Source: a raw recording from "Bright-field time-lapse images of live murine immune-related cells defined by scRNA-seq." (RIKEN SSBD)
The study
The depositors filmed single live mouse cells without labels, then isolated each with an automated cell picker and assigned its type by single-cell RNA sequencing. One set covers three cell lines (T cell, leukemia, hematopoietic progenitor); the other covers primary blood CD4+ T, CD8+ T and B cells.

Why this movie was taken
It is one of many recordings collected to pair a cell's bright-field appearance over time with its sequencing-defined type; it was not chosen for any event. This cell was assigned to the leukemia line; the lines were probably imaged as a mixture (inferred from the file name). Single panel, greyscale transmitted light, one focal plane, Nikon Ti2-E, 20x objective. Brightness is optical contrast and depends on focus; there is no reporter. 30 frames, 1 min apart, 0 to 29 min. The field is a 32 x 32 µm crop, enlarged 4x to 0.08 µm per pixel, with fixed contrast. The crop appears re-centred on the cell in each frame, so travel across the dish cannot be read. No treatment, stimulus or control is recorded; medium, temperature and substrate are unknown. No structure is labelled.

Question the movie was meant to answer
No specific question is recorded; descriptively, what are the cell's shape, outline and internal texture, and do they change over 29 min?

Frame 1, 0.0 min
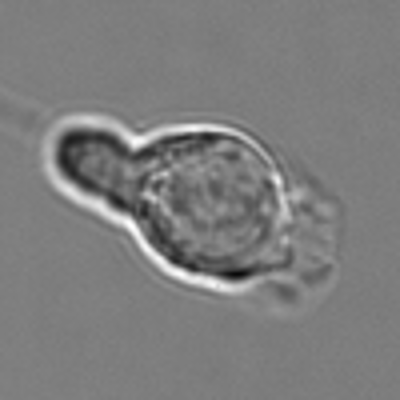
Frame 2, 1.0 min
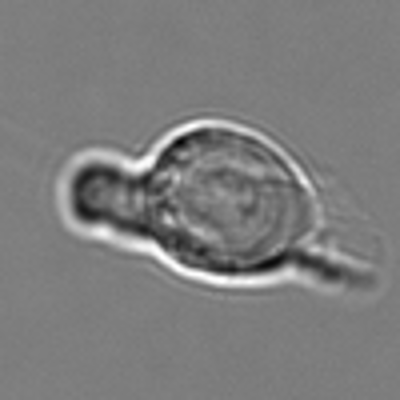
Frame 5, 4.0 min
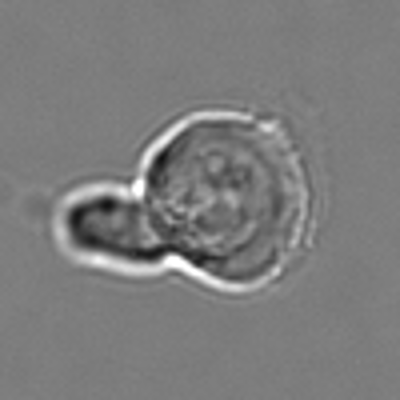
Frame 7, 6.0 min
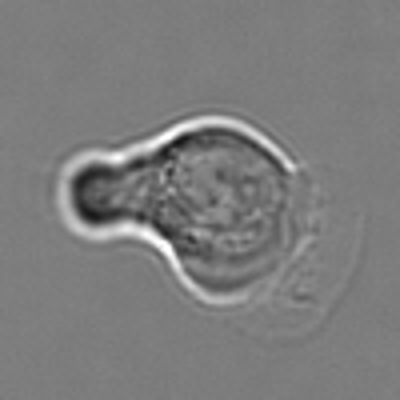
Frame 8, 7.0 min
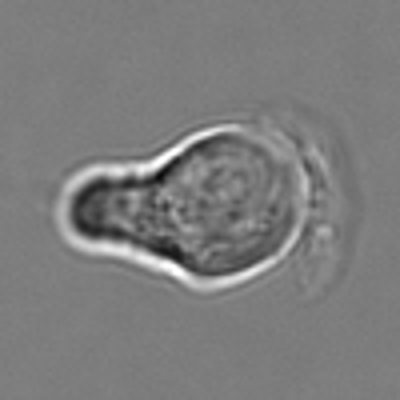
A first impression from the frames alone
The cell surges and returns as if leashed to an outside anchor by its uropod. A faint strand is visible behind the tail on and off throughout (clear at 0, 10, 16-17 and 20-26 min). Late in the movie its direction barely changes while the uropod swings by 35-40 degrees (21 and 27 min). Displacements in the notes, measured against the fixed background, show repeated 25-35 um excursions that end only about 9 um from the start. One return covers about 36 um in a minute, roughly twice or more the cited T-cell crawling speed. Inference: a membrane tether or unreleased rear adhesion stores tension and pulls the cell back when its front lets go. Fluid drag on a weakly attached cell remains a real alternative, and no anchor is in view.

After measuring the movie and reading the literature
Leukemia cell surges and returns on tail strand
One crawling mouse leukemia cell, trailing a thin strand that keeps pointing at roughly the same place outside the picture, moves out front-first and comes back tail-first several times in half an hour, once by 36 micrometres within a minute; that the strand pulls it back is likely but untested.

What could not be tested comes first: the anchor is never in view, nothing cut the strand, and no neighbour shows whether fluid moved. The cause of the returns is therefore inferred, in one cell.

The motion itself is well measured. Each crop is re-centred, which hides travel, but the faint background pattern gives it back: 223 of 224 frame pairs agree and other filters change nothing by more than 0.4 um. Re-centring and enlargement cannot create these excursions, since they are measured against the background. A stage shift of that size would have moved the strand's convergence point too. The strand is visible before background subtraction, though faint secondary lines after subtraction may be residue.

The cell goes out about 30 um to the right twice, then 33 um downward, then less, and ends 9 um from its start. Of 29 steps, 13 are outward and all are front-first; 13 are inward and all are tail-first. This is partly one fact stated twice, because the cell always faces roughly away from the anchor. The largest return is 35.5 um within a minute, against at most 12.6 um outward along the anchor line. Only 2 of 13 inward steps are faster than any outward step, so most returns could be slow retraction, flow or reverse crawling.

A guided fit finds the strand in 30 of 30 frames, weakly in some. The lines meet approximately at one site about 30 um up and left of the start. Leaving a frame out, its direction is predicted to 4.9 degrees (median) over a 66 degree range, and the last nine frames predict earlier cycles to 5-8 degrees. The site is not exact: some frames miss by 11-15 degrees, and fits to three parts of the movie differ by up to about 16 um. The anchor may move, the strand may bend, or the line fits may be loose.

The best reading is a real uropod tether whose tension drives at least the large return, which points within 7 degrees of the anchor. Against a simple spring, the returns at 20-21 min run 32-41 degrees off that line. By calculation, drag at this speed is about 0.06 pN, far below neutrophil tether forces, so a weak strand would suffice.

A second cell of this line trails a strand without recoil; surge-and-return appears in 0 of 5 other movies, only one of which shows free travel. Nearest opened work is T cells held by an undetached rear. What remains new is repeated self-driven stretch and return on one strand, seen once. The uncropped recording, then 1 s imaging with strand cutting, would decide it.

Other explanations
1. Stage shift or tracking error. Registration is over-determined, and a 30 um stage shift would carry the anchor with it, contrary to the cross-cycle prediction. Smaller stage shifts of several um are not excluded by the loose anchor. 0.03 for the main excursions.
2. Fluid flow moving a loosely held or tethered cell. It could orient the cell and return it when it stops or reverses. Against: outward motion stays at crawling speed with a ruffling front leading, and the flow would have to run away from the anchor in directions about 57 deg apart (frames 12 and 19). For: the slanted returns at 20->22 and the sideways step 13->14. No neighbours to test it. 0.15.
3. Active reverse crawling. Unlikely for the 35.5 um return, with the front still facing away; not excluded for the slower returns. 0.10 overall.
4. Strand nature, undecided: retraction fibre or membrane tether from a rear adhesion 0.5; nanotube or bridge to another, possibly sister, cell 0.4 (block anchors that disagree would suit a moving anchor); foreign fibre 0.1. A dark bead is seen in some frames but not in 14, 15, 22 or 28 with 8-11 um of strand in view, against a midbody fixed on the visible strand.

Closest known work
Nearest opened: PMC2994845 (passages), calpain 2 and LFA-1 in T cells. Same: a rear that fails to detach restrains an advancing front, until adhesions rupture; control crawling about 13 um/min. Differs: inhibitor-induced, uropod lost, no repeated return on a strand in the passages read.
PMC8230032 (opened, passages), neutrophil tether review. Same: extensible tethers, up to about 20 um, that can retract. Differs: pulled by flow or instruments.
PMC8058417 (opened, passages). Same: rear VLA-4 adhesion could anchor a uropod. Differs: no leash motion.
PMC5357912 (opened, passages). Same: nanotubes lengthen as cells migrate. Differs: virus-infected cells, hours, no recoil.
PMC9786993, migrasomes on retraction fibres (not opened, abstract). PMC3656870, monocyte tethers (not opened, abstract).
Left as new: one cell's repeated, self-driven stretch and return on the same strand, not found in ten searches of openly licensed papers.

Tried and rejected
Fine-scale noise registration failed on large steps; the coarser pattern was used. The no-displacement null is degenerate, and the shuffled-path null has the same median cost (44.3, against 16.0 for the real path), so that contrast is weaker than 40 independent trials suggest; cross-cycle and leave-one-out prediction carry the argument. No serially correlated null was run, and the cycles give only three or four distinct directions. The bead is not a stable marker. One robustness script failed and was rerun. An earlier draft said flow directions about 90 deg apart; measured from the anchor they are about 57 deg.

